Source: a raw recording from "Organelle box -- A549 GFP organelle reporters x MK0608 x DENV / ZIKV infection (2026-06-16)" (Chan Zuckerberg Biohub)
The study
Live human lung A549 cells carrying one GFP organelle marker and one mCherry virus reporter are filmed with or without dengue or Zika virus, in MK-0608 (an inhibitor of viral genome replication) or DMSO vehicle.

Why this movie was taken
One of 16 fields of well D6 (Zika virus plus MK-0608, 30 uM); comparison wells are uninfected/DMSO (A6), uninfected/MK-0608 (B6) and Zika/DMSO (C6). Top left: GFP-G3BP1, a stress granule marker (maximum projection, perhaps not the cells' whole depth). Top right: label-free phase, one plane. Bottom left: mCherry pAL17, a Zika translocation sensor; from general knowledge, not the record, such sensors are ER-anchored and enter the nucleus once cut by viral protease. Bottom right: merge, GFP green, mCherry magenta. Spinning-disk confocal, 0.353 µm per pixel. Four frames, 0, 6, 12 and 18 h after the first; filming began a few hours after virus was added, dose not given. Cells can move, divide or detach unseen between frames. Fixed contrast, gamma 0.7, bright parts may saturate; no bleaching, drift or focus correction. Fields of one well may overlap and are not independent replicates.

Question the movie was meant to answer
In Zika-exposed cells given MK-0608, do the distributions of G3BP1 and the sensor change over 18 h, in which cells, and how does this compare with the other wells?

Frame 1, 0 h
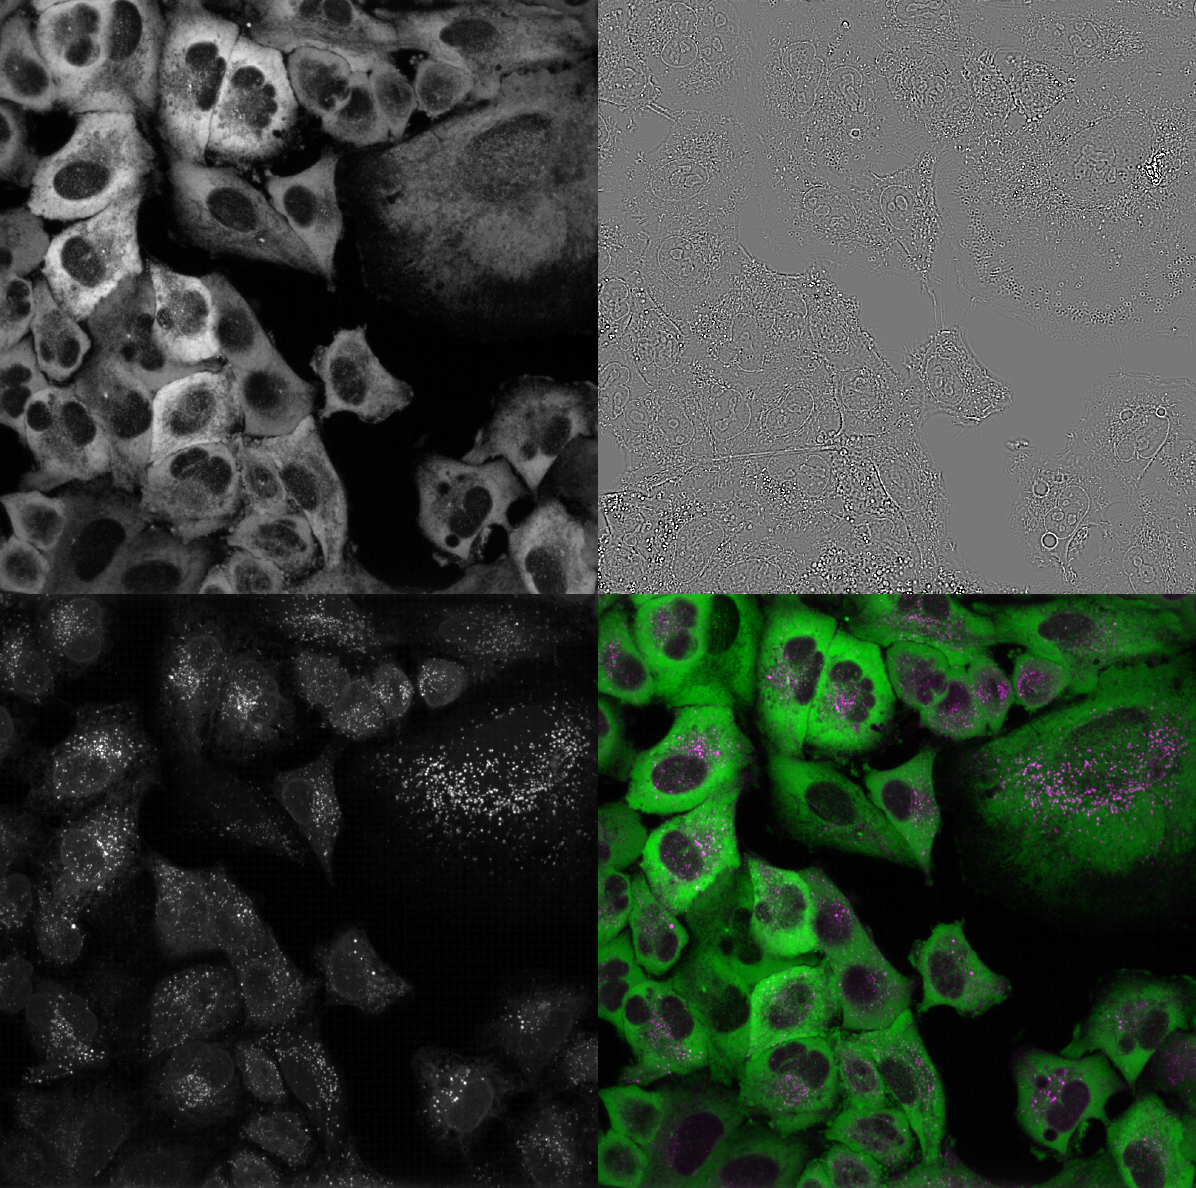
These A549 cells show no clear sign of a stress response or of viral protease activity at this point. G3BP1 is an RNA-binding protein that normally stays dispersed in the cytosol. When translation initiation stalls and untranslated mRNA accumulates, it condenses with that RNA into stress granules. Here it fills the cytoplasm smoothly and is largely excluded from nuclei, with no convincing granules; its level differs between neighbours, probably because of expression.

Zika genomes are translated at the ER into a polyprotein that NS2B-NS3 protease helps cut. That protease should also free the sensor to enter nuclei. MK-0608, a nucleoside analogue, is known to inhibit the viral polymerase, so incoming genomes might be translated but little amplified, leaving little protease. The experiment asks whether both reporters then stay at rest.

The sensor still looks tethered: beneath bright cytoplasmic puncta, a fine haze spreads through the cytoplasm and outlines many nuclei, as expected for a reporter anchored in the ER and its continuous nuclear envelope. The puncta, often clustered beside the nucleus, may be reporter held in lysosomes or aggregates. Weak signal over nuclei is a baseline also present in uninfected cells, not evidence of cleavage. Several cells have lobed or multiple nuclei, and one is giant and widely spread, suggesting polyploidy or failed division; lobed nuclei are common in the uninfected wells too, so nothing ties this to virus. Which cells took up Zika cannot be told.

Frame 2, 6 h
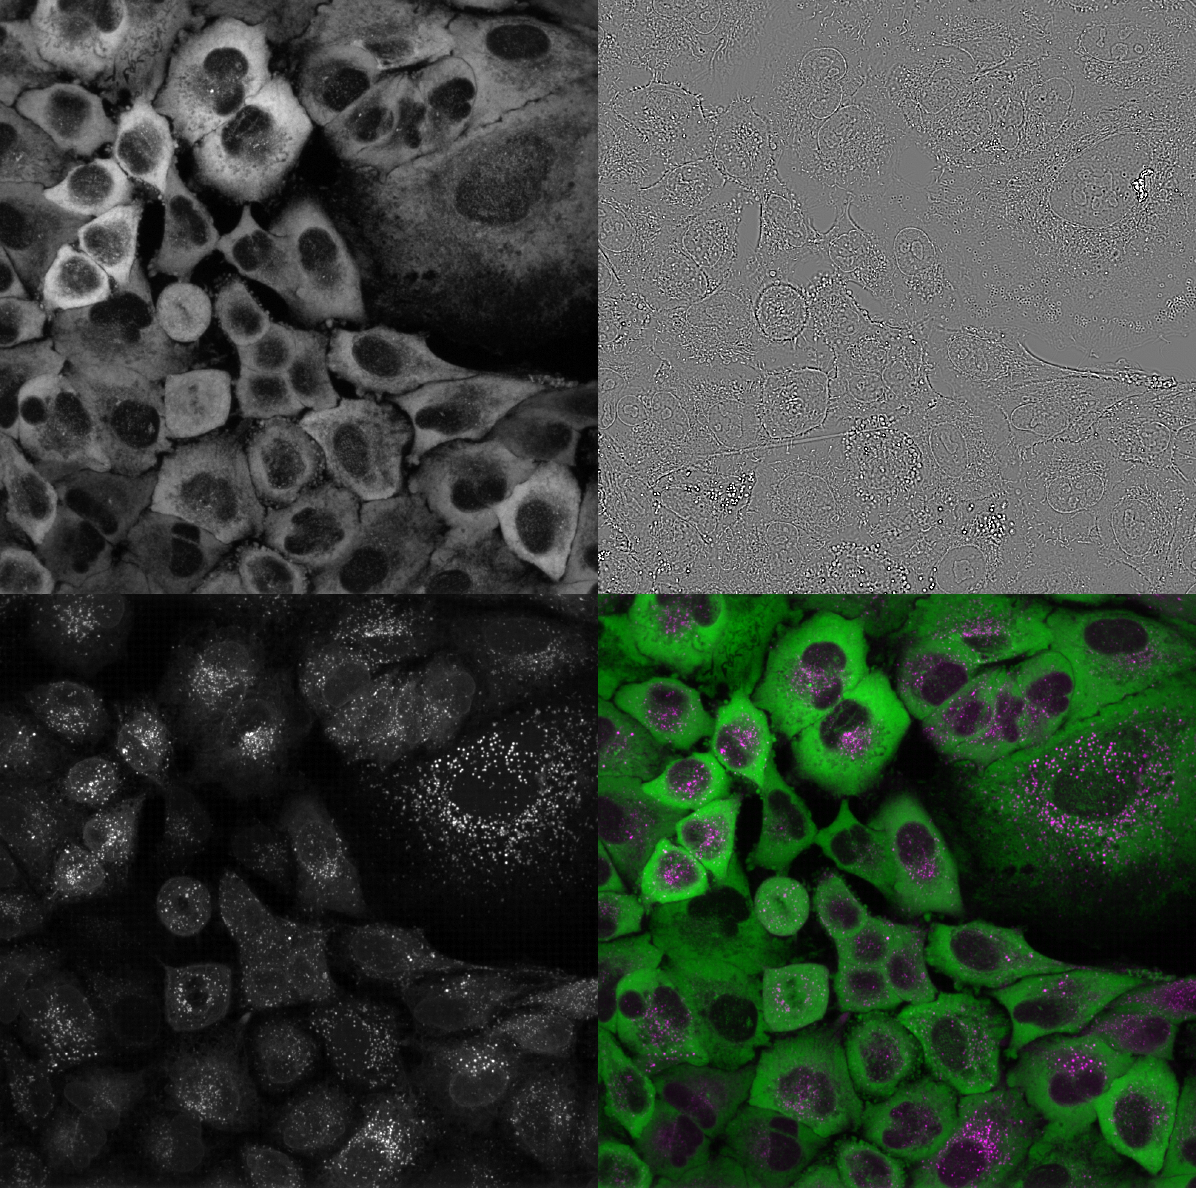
The cells are still growing and dividing, with no convincing stress granules and no sensor shift to nuclei. Two compact, rounded cells are probably in mitosis: their G3BP1 now fills the cell without a nuclear hole, as expected once the nuclear envelope breaks down, leaving a small dim centre that is probably the condensed chromosomes. Sensor puncta lie around that centre. Four small G3BP1-rich cells now sit near where two similarly bright cells were, so they may be their daughters, though the divisions fell between frames. Neighbours have also spread or moved into much of the open space.

Elsewhere G3BP1 stays smooth, which argues against a strong translational arrest. The sensor remains punctate, most clearly in the giant cell, whose puncta now ring a dark nucleus; faint haze in other nuclei resembles the baseline. Effective MK-0608 would fit this, but so would little infection or too little time for protease to accumulate, so the Zika/DMSO well is needed.

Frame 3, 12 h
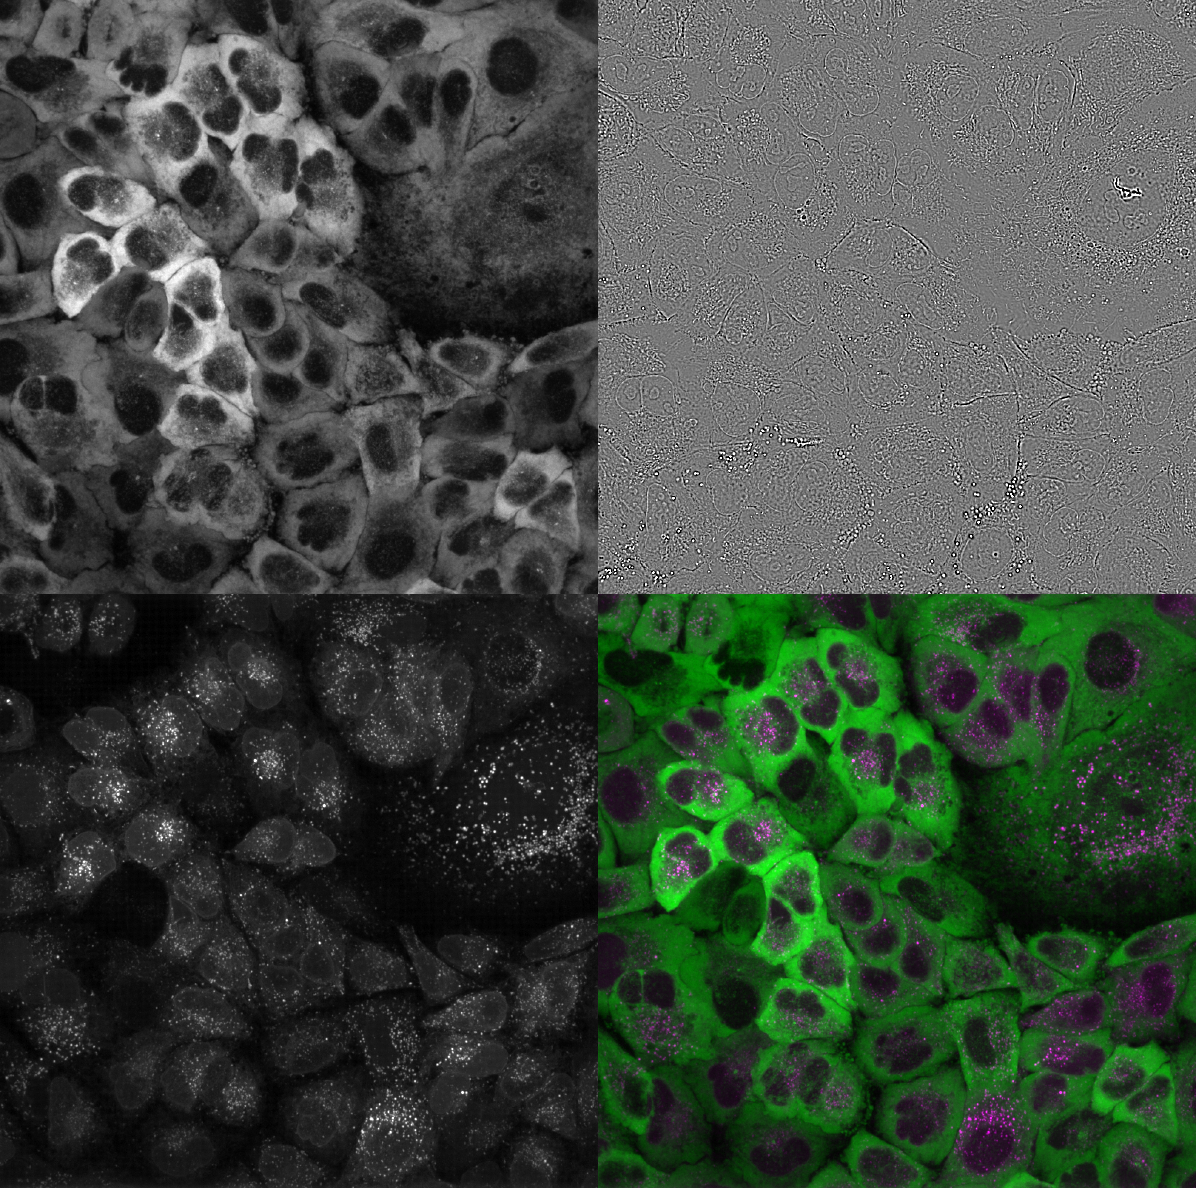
Proliferation still dominates this interval, and neither reporter shows a population-wide response to virus. The two cells read as mitotic at 6 h are no longer rounded. Flattened cells with nuclei that exclude G3BP1 occupy their area, so they have probably divided and rebuilt their nuclear envelopes. The two large G3BP1-rich cells have given way to a cluster of at least four smaller ones, probably their progeny. High G3BP1 running in such clusters suggests inherited expression rather than a response to infection. A new rounded pair near the field edge, with G3BP1 surrounding small dim centres, may be in or just leaving mitosis.

G3BP1 elsewhere remains smooth, without convincing stress granules. Several nuclei are indented around clustered sensor puncta, consistent with organelles gathered near the centrosome. Most cells keep the ER-like sensor haze and outlined nuclei. A few nuclei look more evenly filled, perhaps the first cleavage, but only about 5% are at least twice as bright as their cytoplasm, no more than in uninfected wells. In the two Zika/DMSO fields sampled, about half already are at this time, and many cells hold granules. Infection without drug has therefore advanced much further, so MK-0608 has probably held viral protein production back. Continued division argues against severe toxicity.

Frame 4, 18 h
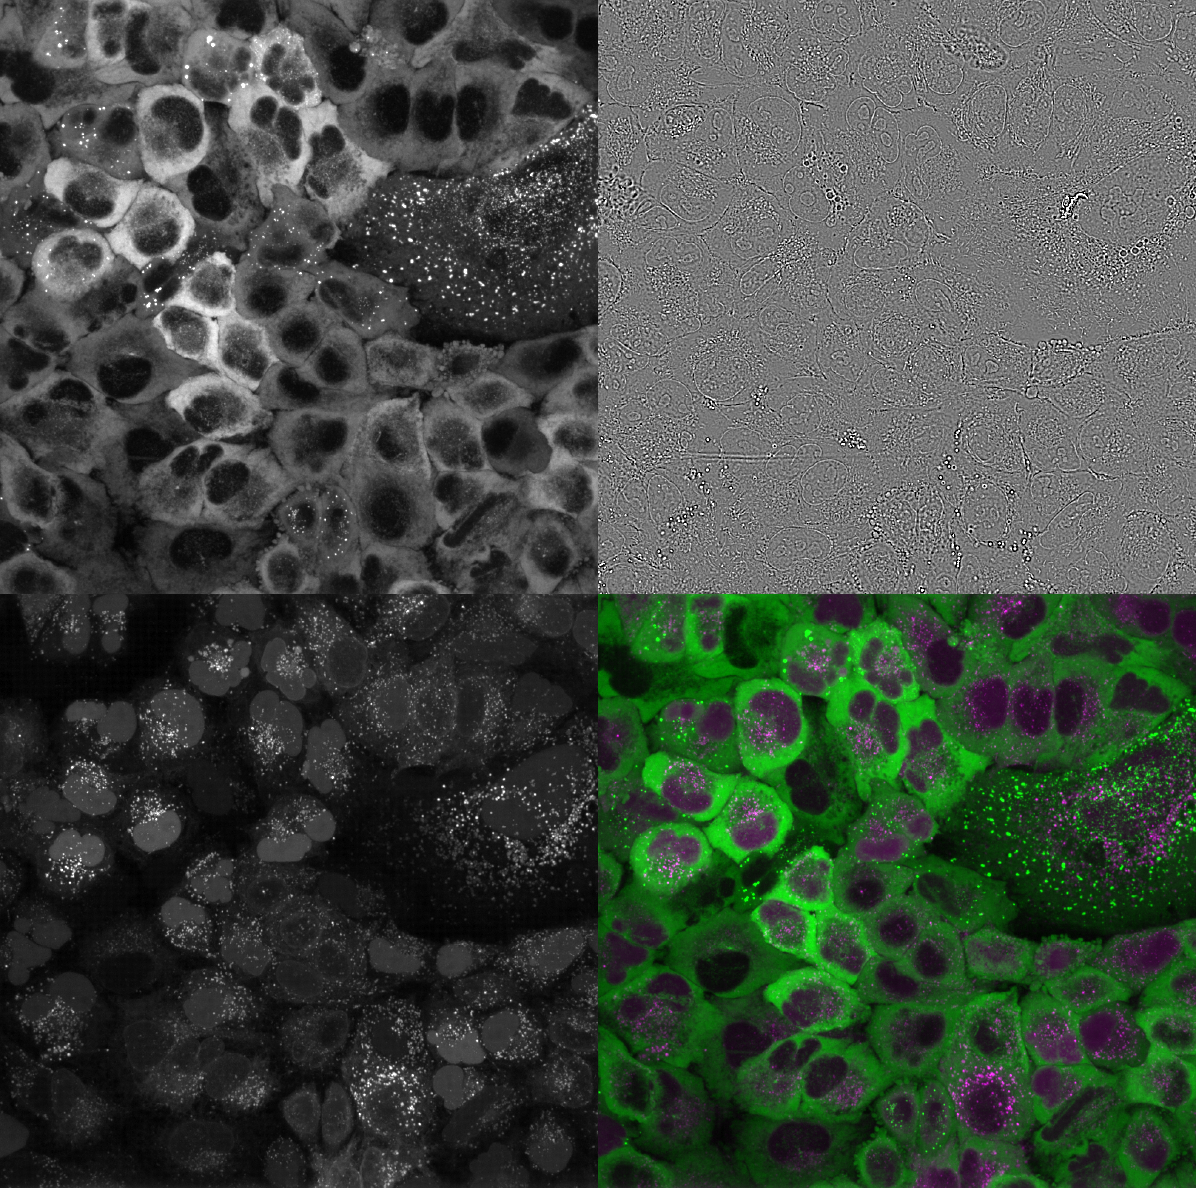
Both reporters have now changed clearly. Many nuclei fill evenly with sensor while the ER-like haze around them fades; neighbours that keep the haze still have dark, outlined nuclei, so this is relocation rather than uniform brightening. Viral protease has probably cut the sensor free, implying that Zika proteins accumulate in these cells despite MK-0608. About a quarter of measured nuclei are at least twice as bright as their cytoplasm, against about 60% in Zika/DMSO and almost none in either uninfected well. Zika/DMSO had passed this level by 12 h, so the drug appears to delay and reduce the response without a complete block.

G3BP1 has condensed into granules in a subset of cells, most strikingly throughout the giant cell, whose nucleus has also gained sensor. The granules are largely separate from sensor puncta, as expected for stress granules. Their absence from uninfected cells given MK-0608 argues against the drug alone as the cause. Viral double-stranded RNA may have activated PKR: in infected A549 cells elsewhere, PKR-dependent eIF2α phosphorylation rises after 12 h of infection and peaks at 24 h (PMC10653888).

The overlap is mostly one-way. Most granule-bearing cells have sensor-filled nuclei, including a weak expresser beside the giant, whereas many cells with nuclear sensor keep G3BP1 smooth. In other studies, Zika suppresses stress granules (PMC6613768), which might explain these.

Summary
G3BP1 reports whether stalled mRNA is gathering into stress granules, and the sensor should report Zika protease by leaving the ER for nuclei. MK-0608 should limit viral genome copying, and so the viral protein made from new copies.

From 0 to 12 h the cells mainly grew. G3BP1 stayed smooth, and the sensor stayed in cytoplasmic puncta and an ER-like haze, with perhaps a few early-filled nuclei at 12 h. Two probable mitotic cells at 6 h were replaced by flattened cells by 12 h, and the layer filled most of the open space.

At 18 h many nuclei contained smooth sensor and their cytoplasmic haze had faded, probably because protease had accumulated. G3BP1 had condensed into granules in a minority, including the giant cell. The main changes appeared between 12 and 18 h, but their order is unknown. Viral RNA sensing through PKR is a plausible trigger for the granules.

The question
Both distributions change. Sensor fills nuclei in many cells by 18 h, notably the G3BP1-rich cluster and a group on the opposite side of the field. Granules appear in fewer cells, most of which also have nuclear sensor.

The comparison wells support a virus-dependent response that MK-0608 delays and reduces. Nuclei at least twice as bright as their cytoplasm made up about 5% at 12 h and 25% at 18 h here (2% and 37% in a second field of this well), but about half and 60% in two Zika/DMSO fields, where granules were already common at 12 h. One field from each uninfected well showed neither change, which argues against drug, culture age or sensor drift as the cause. Incomplete inhibition is plausible: published half-effective doses for flaviviruses, including Zika, are around 5–15 µM in other cells (PMC4862633), not far below 30 µM. One well per condition and unknown infection rates leave the size of the effect uncertain.

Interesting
1. Granules seem to form mainly within the set of cells with nuclear sensor, but many such cells have none. Protease activity may precede granules, granules may be brief, or Zika proteins may suppress them. The one-way pattern is fairly clear, and also holds in Zika/DMSO; a few granule-bearing cells are ambiguous. Imaging every 10–15 min, then staining for NS3, double-stranded RNA and phospho-PKR, would test this.

2. The giant cell forms abundant granules throughout its cytoplasm, and its nucleus becomes roughly twice as bright in sensor between 12 and 18 h. G3BP1 between the granules is dimmer in parts of the cell body, though spreading could contribute. A large, probably polyploid cell might take up more virus or be more stress-prone, but one cell supports no rule. DNA content, viral RNA and granule load could be measured in many cells. A puromycin pulse would test translation, because one study found no PKR-dependent arrest in Zika-infected A549 cells (PMC10653888).

3. Sensor-filled nuclei are common in a cluster of probable relatives. Infection could pass to daughters or spread locally, or higher sensor expression could make cleavage easier to see. Confidence is low. Lineage tracking, with nuclear-to-cytoplasmic ratios normalised to total sensor and a non-cleavable sensor as control, would separate these.

